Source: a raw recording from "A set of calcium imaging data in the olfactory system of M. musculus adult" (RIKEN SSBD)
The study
Two-photon GCaMP imaging in living adult mice of sensory neuron cell bodies, their axon terminals in glomeruli, and mitral/tufted cells, comparing activity during nasal airflow (natural breathing, artificial sniffing or continuous flow) and during odors at several dilutions.

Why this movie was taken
It is one recording of that collection, with benzaldehyde at 1:10000 (inferred from a label) and one artificial sniff per 0.6 s (inferred). The target is mitral/tufted cells, probably dendrites in glomeruli (inferred); GCaMP variant not recorded. Both panels show the same 509 x 24 µm strip, 0.66 µm per pixel, enlarged 3x. Top: gray fluorescence, lightly smoothed. Bottom: blurred dF/F against the mean of 41-46 s: black no change, red +30%, yellow +80%, white +150% or more, blue -25%, cyan -50%. There are 188 frames, 0.106 s apart, each the mean of 3 scans, covering 41.0-60.8 s of a 315 s recording. Odor onset, first of six presentations, is inferred at about 48 s. Detector offset was not subtracted; motion and bleaching were not corrected.

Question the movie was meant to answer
Does fluorescence in this strip change with the sniff cycle or around the inferred odor onset, and if so where and when?

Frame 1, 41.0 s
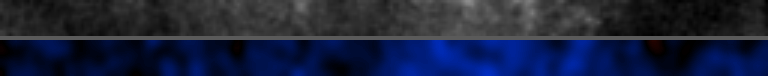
Mitral and tufted cells, the output neurons of the olfactory bulb, are probably what carries GCaMP here, seen mainly as apical dendrites branching inside glomeruli. Each glomerulus gathers axons from sensory neurons that share one odorant receptor. Those axons release glutamate onto the dendritic tufts, while local interneurons inhibit both partners, and depolarised tufts admit calcium, which GCaMP reports. In other work, airflow alone can drive this pathway, because many sensory neurons also respond to mechanical pressure, so bulb activity can follow the sniff before any odor arrives. The recording asks whether these cells follow sniffs drawn about every 0.6 s (if flow is periodic), and what benzaldehyde, expected near 48 s, adds.

At this moment, before odor, the cells sit in a low-calcium phase: GCaMP is modestly below its 41–46 s average along most of the strip. The deepest dip falls on the brightest neuropil, plausibly one or more glomerular tufts, whereas the dim tissue beside it is nearer its mean. Such a shared dip would fit the trough between sniff-driven inputs, but tissue motion or a slower baseline shift could look the same in one frame. Whether it reverses within a sniff period will help separate these.

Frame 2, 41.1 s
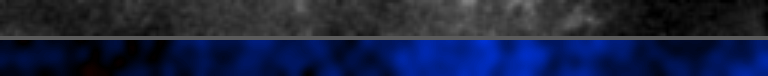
The mitral/tufted dendrites remain in their low-calcium phase, with no sign yet of a new sniff-driven rise. Across the brightest neuropil, the probable glomerular tufts, the GCaMP dip looks slightly deeper and more continuous, as a patch that was closer to baseline a tenth of a second ago now matches its surroundings. That would fit calcium still being pumped out of the tufts and GCaMP slowly releasing it after an earlier input, perhaps with interneuron inhibition holding the dendrites down. However, a single step this small is no larger than frame-to-frame flicker, so I would not call it a response.

The dim tissue beside the tufts again stays nearer its mean. This contrast is weaker evidence for tuft-specific activity than it seemed, because an unsubtracted detector offset can shrink fractional changes where fluorescence is low.

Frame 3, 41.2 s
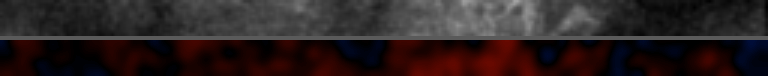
The mitral/tufted dendrites have switched from their low-calcium phase to modestly above the 41–46 s average, within about a tenth of a second. The swing is largest in the bright neuropil, the probable tufts, where GCaMP goes from about 15% below its mean to about 8% above it, and smaller rises reach much of the remaining strip. This is well beyond the earlier flicker. With no odor expected yet, a volley of airflow-driven glutamate release arriving in many glomeruli together could produce it, as calcium enters the depolarised tufts and GCaMP binds it.

Movement is the main alternative, because a pulse-linked or breathing-linked shift would also be near-simultaneous everywhere. The fine processes stay in place to within about 0.3 µm as they brighten, so sideways displacement cannot explain the rise, although a small change in depth still could. A slow baseline drift, raised earlier, now looks unlikely; a calcium response should decay over the next few frames, whereas movement could snap back.

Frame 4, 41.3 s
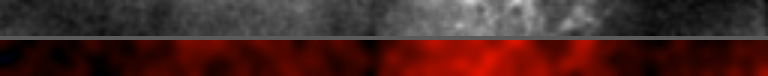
The probable mitral/tufted tufts are still gaining calcium: GCaMP in the bright neuropil climbs from about 8% to about 20% above its mean, reaching 28% in places, and the small patch beside the tufts that had lagged below its mean now joins in. The rise has continued over two successive frames. That fits sensory axons continuing to release glutamate, with calcium entering the dendrites while GCaMP, slower than the synaptic input, keeps binding it.

The tissue flanking the tufts rises much less, and a narrow band at one edge of the bright neuropil gains only about 6%. This band could mark a border between glomeruli with different airflow sensitivity, although the uncorrected offset still exaggerates such contrasts. The build-up favours a calcium transient over a single jerk of the tissue, and the fine dendritic texture stays within about 0.1 µm of its average position, so movement is unlikely to be a large contributor. One rise cannot yet establish a sniff rhythm.

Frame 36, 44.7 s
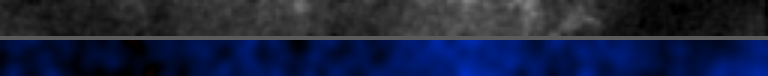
The probable mitral/tufted tufts have settled into a regular rhythm before the expected odor, filling and emptying with calcium about once every 0.6 s. Six peaks fall between 41.3 and 44.4 s. They vary from about 7% to 22% above the mean without a trend, while each trough returns to about 11–17% below. After the 44.4 s peak the tufts fall about 34 points in 0.3 s, fitting sensory glutamate release ending while the dendrites clear calcium and GCaMP releases it. The spacing equals the inferred interval between artificial sniffs, which supports airflow-driven input, though no airflow record marks the inhalations.

The intermediate tissue and the far end rise and fall with the tufts, while the end opposite the far end moves only a few percent. The narrow band at the edge of the bright neuropil gains only about 6% on the first and last of these peaks, so it remains a plausible glomerular border. Lateral displacement is too small to explain the swing; a rhythmic change in depth remains possible.

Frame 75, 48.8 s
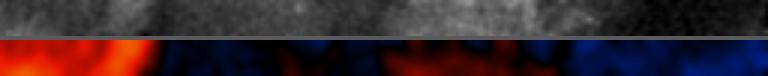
One group of mitral/tufted dendrites has begun a strong response of its own, probably the first benzaldehyde-driven one. Until now the central tufts had gone on swinging through seven more 0.6 s cycles, peaking about 12–16% above their mean, while the tissue at one end of the strip stayed within a few percent of its own. Then, in roughly 0.1 s, the end group's GCaMP jumped to about 25–45% above the mean. The active zone spans about 100 µm and stops at a sharp curved border, as expected of a glomerulus whose receptor binds the odorant, though two adjoining glomeruli are possible. The weak airflow swing here had made it easy to take for flanking tissue, but it now looks like odor-responsive neuropil.

The central tufts turned modestly positive in the same frame, although their rhythm was due for a trough, so odor input probably reaches them too. The opposite end stayed below its mean. Movement explains this selective jump poorly, because the fine central processes barely shift. Onset about 0.8 s after the inferred valve time fits odor travel plus the wait for a sniff, but one frame cannot show sniff-locking.

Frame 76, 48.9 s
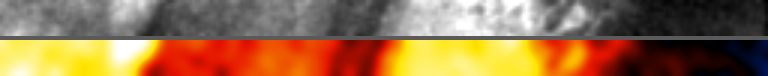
The odor volley has now fully recruited the central tufts, so at least two groups of mitral/tufted dendrites are strongly active. Within about 0.1 s, GCaMP in the central tufts leaps from about 5–10% to about 100% above its mean, some six to seven times a typical pre-odor peak. The end group is slightly further along, averaging about 110% and reaching about 150% in the patch beside its curved border. In other work on mouse glomeruli, larger responses tend to begin earlier in the sniff, and the most sensitive glomeruli are reported to lead (PMC12236928), which could explain this order. The lead is shorter than one frame, so it is barely resolved.

The tissue between them rises only about 30–50%, still with sharp borders, so it may be a weaker glomerulus or partly scattered light from its neighbours. The far end only returns toward its mean. Such large, unequal gains make movement a poor main explanation.

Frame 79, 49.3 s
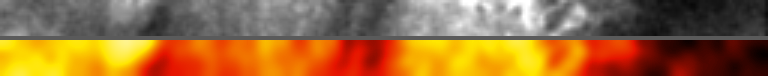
The first odor response has peaked and begun to subside, as the mitral/tufted dendrites clear calcium faster than new input supplies it. At 49.1 s the central tufts reached about 130% above their mean and the end group about 120%, where the displayed range clips its brightest parts. Both groups then held high for about 0.1 s and fell together in the last step, to about 70% and 80%. The dark gaps and fine processes in the central neuropil barely moved, so this is mostly a real calcium change.

The tissue between them briefly reached about 45–80%, most strongly in a patch separated from the central tufts by a less responsive band. Scattered light alone should fade with distance, so a weaker responsive glomerulus is now likelier. The far end stays only slightly above its mean.

The shared fall, about 0.4 s after onset, would fit a pause between sniffs, with interneuron inhibition possibly helping. Signal remains well above pre-odor levels, so another sniff could build on it.

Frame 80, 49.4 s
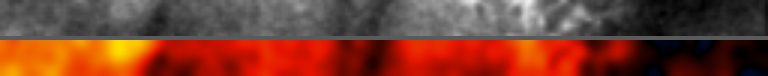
The odor response is now decaying unevenly across the mitral/tufted dendrites. GCaMP in the central tufts drops by more than half in 0.1 s, from about 70% to about 30% above its mean. The end group, which led the rise, falls only from about 80% to 54%, with one patch still near 75%. Its sensory axons may be releasing glutamate for longer, or its dendrites may be less inhibited.

The central fall is quick for GCaMP decay alone in many variants. The 0.6 s rhythm seen before odor was due for its downswing here, so part of the drop is probably that same cycle, although its usual size would supply well under half of this fall.

The intermediate tissue keeps about 20–35%, while the narrow band between it and the central tufts drops to about 7–15%. That dip between two active zones further supports a separate, weaker glomerulus over light scattered from the central tufts. Both main groups remain above their means, so the response has not ended.

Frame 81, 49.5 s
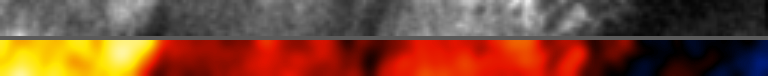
The end group of mitral/tufted dendrites has begun a second odor-driven rise before its first one cleared. Its GCaMP climbs within about 0.1 s from an average of about 54% to 83% above its mean, and past 100% in its most active patch, behind the same sharp border as before. This comes about 0.64 s after the first onset, close to the 0.6 s rhythm before odor, so a new inhalation probably delivered more benzaldehyde to its sensory axons. One interval cannot prove sniff-locking, and a companion recording of the same field labelled continuous airflow also shows two odor peaks about 0.6 s apart, so the odor supply itself may be pulsed.

The central tufts have only stopped falling, holding near 30%, so the end group leads again, which strengthens the earlier hint of a real timing difference. Its smaller drop at 49.4 s may have been the start of this input rather than prolonged release or weaker inhibition.

The intermediate tissue stays near 20–30%, showing no new volley yet. The far end slips slightly below its mean; inhibition is possible, but a low phase of the strip-wide swing is enough to explain it.

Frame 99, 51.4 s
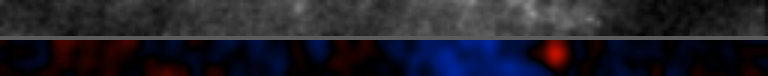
The mitral/tufted dendrites have completed a second odor volley and then returned to baseline, so sensory input no longer outpaces calcium clearance. The second rise carried the end group back to about 120% at 49.6 s and the central tufts to about 108% at 49.7 s, nearly matching the first. Both then fell steeply. The central tufts were back at their mean by 50.1 s, when the end group made a small third step, from about 34% to 39%, before decaying to within a few percent by 50.7 s. That step, one cycle later, may be a last weak odor sniff reaching only the more responsive glomerulus. Odor shut-off, receptor adaptation or inhibition could end the response.

The 0.6 s swing continues without the large odor gain, but the central upswings now stop near the mean (0–1%) while their troughs, about 15–17% below, are no deeper than before. Lingering interneuron inhibition or adaptation of the airflow input could trim them.

One compact spot beside the central tufts stays about 15% above its surroundings, up to 25% above its own mean, where a dark gap between bright processes has filled in. The surrounding processes hold their positions, so a slow local change, perhaps calcium in one cell body or process, is likelier than a tissue shift; a small blood vessel is also possible.

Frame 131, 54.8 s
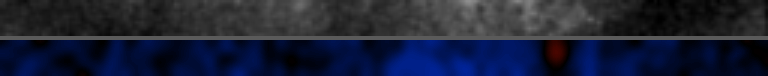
The mitral/tufted dendrites have settled back into the strip-wide 0.6 s oscillation, but the central tufts now swing lopsidedly, while no large, selective odor-like rise returns. Since 51.4 s their upswings have reached only about 1–9% above the mean, against about 15% before odor, whereas their troughs still go to about 14–18% below. At the latest cycle GCaMP peaks about 10% up, then falls within 0.2 s to 11% below. The intermediate tissue and the dim region keep upswings of roughly their pre-odor size. Bleaching or a strip-wide change of focus would not easily single out the strongly odor-driven tufts, so receptor adaptation or lingering inhibition is plausible. Airflow-driven input probably continues, now delivering less excitation there.

The group that had led the odor response stays within about 4% of its mean, so recovery holds 3 s later.

The compact spot beside the central tufts joins the swing, falling from about 25% to 10% at its brightest, yet holds about 12–17% above its surroundings throughout. Because neighbouring processes keep their positions, slow calcium in one cell or process remains likelier there than displaced tissue.

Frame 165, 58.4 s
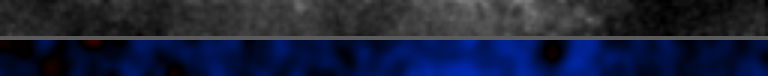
The mitral/tufted dendrites remain in the strip-wide 0.6 s oscillation about ten seconds after the inferred odor onset, with no renewed odor-sized response. The central upswings stayed small until about 57.5 s, reaching 1–8%, and then recovered to about 13% at 58.2 s, near the pre-odor average of 15%. They fall over about 0.2 s to about 12% below. A reduction that lasts roughly seven seconds and then eases fits slow recovery from adaptation or inhibition better than cycle-to-cycle variation or bleaching, though a slow focus change cannot be excluded.

The end group that led the odor response barely joins the swing, staying within a few percent of its mean as it did before odor, so strong benzaldehyde sensitivity does not predict a large oscillation. Even dimmer tissue toward the far end swings about three times more, so the uncorrected offset alone does not explain the quiet end group. If airflow drives the swing, receptor type may set each glomerulus's mechanical sensitivity.

The compact spot beside the central tufts falls to near its mean and now stands only about 5–10% above its surroundings, so its slow rise is fading.

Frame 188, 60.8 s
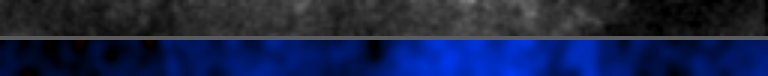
The mitral/tufted dendrites end the movie still in the strip-wide swing, with no renewed odor-sized response. In the last cycle GCaMP reaches about 5% above its mean in the central tufts and 8–10% at the far end, then falls for about 0.2 s, leaving the central tufts about 19% below. Ending airflow input and calcium clearance could produce this. The bright processes keep their places while dimming, which argues against sideways movement but not a shift in depth.

The central peaks of the last 2.5 s, first about 11–12% and then about 6%, are still below the pre-odor average and the troughs slightly deeper. Recovery of the airflow response is therefore incomplete or uneven; lingering inhibition, adaptation or focus could contribute. The end group that led the odor response still moves only about 3% either way, so its weak part in the airflow swing is a steady trait. The compact spot has sunk back to its surroundings, ending a slow change that lasted about ten seconds.

Overall, benzaldehyde probably drove the large, selective rises from 48.8 s. The smaller swing keeps a steady 0.6 s period, which favours the artificial sniff as its driver, although no airflow record proves locking.

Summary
Mitral and tufted cells, the bulb's output neurons, probably carry GCaMP here in dendrites that receive glutamate from sensory axons within glomeruli. Before odor, calcium in the central tufts swings from about 15% below to about 15% above its mean, up to 22%, once every 0.60 s. The intermediate tissue and the far end share this rhythm; the end group barely does.

At 48.8 s the end group jumps selectively. By 49.1 s it reaches about 120% and the central tufts about 130%, while tissue between them gains about 60% and the far end little. Both partly decay by 49.4 s, then a second volley from 49.5 s brings them back to about 120% and 108%. The central tufts return to their mean by 50.1 s; the end group adds a small third step and clears by 50.7 s. Odor shut-off, adaptation or inhibition could end the response. The rhythm continues, with central upswings cut to about a third until about 57.5 s, then partly recovering.

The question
Yes for both kinds of change, with causes inferred. Around the inferred odor onset, from 48.8 to about 50.5 s, fluorescence rises strongly in the sharply bounded end group and central tufts, less between them, and hardly at the far end. Benzaldehyde is the probable cause, but this is one presentation with inferred timing.

Fluorescence also cycles in most of the strip at 0.60 s, with the same period before and after odor. This matches the inferred sniff period and supports periodic flow. A companion recording of the same field labelled continuous airflow lacks the rhythm, showing only weaker, irregular swings, so heartbeat or natural breathing is an unlikely source. Sideways tissue movement between the two phases is under 0.1 µm on average. Airflow-driven sensory input is therefore the best explanation, though without an airflow trace locking is unproven, and a pump-linked shift in depth is not excluded. The two odor peaks fall within about 0.1 s of expected upswings, but the continuous-flow recording also has two odor peaks about 0.6 s apart, so they may reflect pulsed odor delivery.

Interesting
1. The end group leads the central tufts by a fraction of a frame: about 20–50 ms by interpolated half-rise at both volleys here, and about 70 ms at both in the continuous-flow recording. Its receptors may be more sensitive, or odor may reach its axons earlier. Moderate to good confidence in the order, low in the cause. Faster scanning across concentrations, locked to a flow sensor, would test this.

2. Central upswings average about 4% from 50.3 to 57.5 s, against 15% before odor, while troughs hardly change and upswings elsewhere stay near normal. Receptor adaptation or lingering interneuron inhibition may reduce airflow input to the odor-driven tufts. Moderate confidence in the change, low in the cause, because local focus could drift. Compare all six presentations with blank trials, add a calcium-insensitive reference label, and image sensory terminals alongside.

3. Odor gain and airflow swing are not matched: the end group has one of the largest odor responses but swings only about 4 points peak to trough throughout, whereas dimmer tissue that hardly responds to odor swings about 12. An uncorrected offset should shrink the dimmer tissue more, so receptors may differ in mechanical sensitivity. Moderate confidence in the mismatch, low in the cause. Offset-corrected responses to graded odorless flow, with nasal pressure recorded, would test it.

4. After the odor, a compact spot beside the central tufts fills a dark gap and stays up to about 17% above its surroundings, fading over about ten seconds while neighbouring processes keep their places. Slow calcium in one cell is possible, as is a small vessel. Low confidence; its recurrence across presentations would be telling.

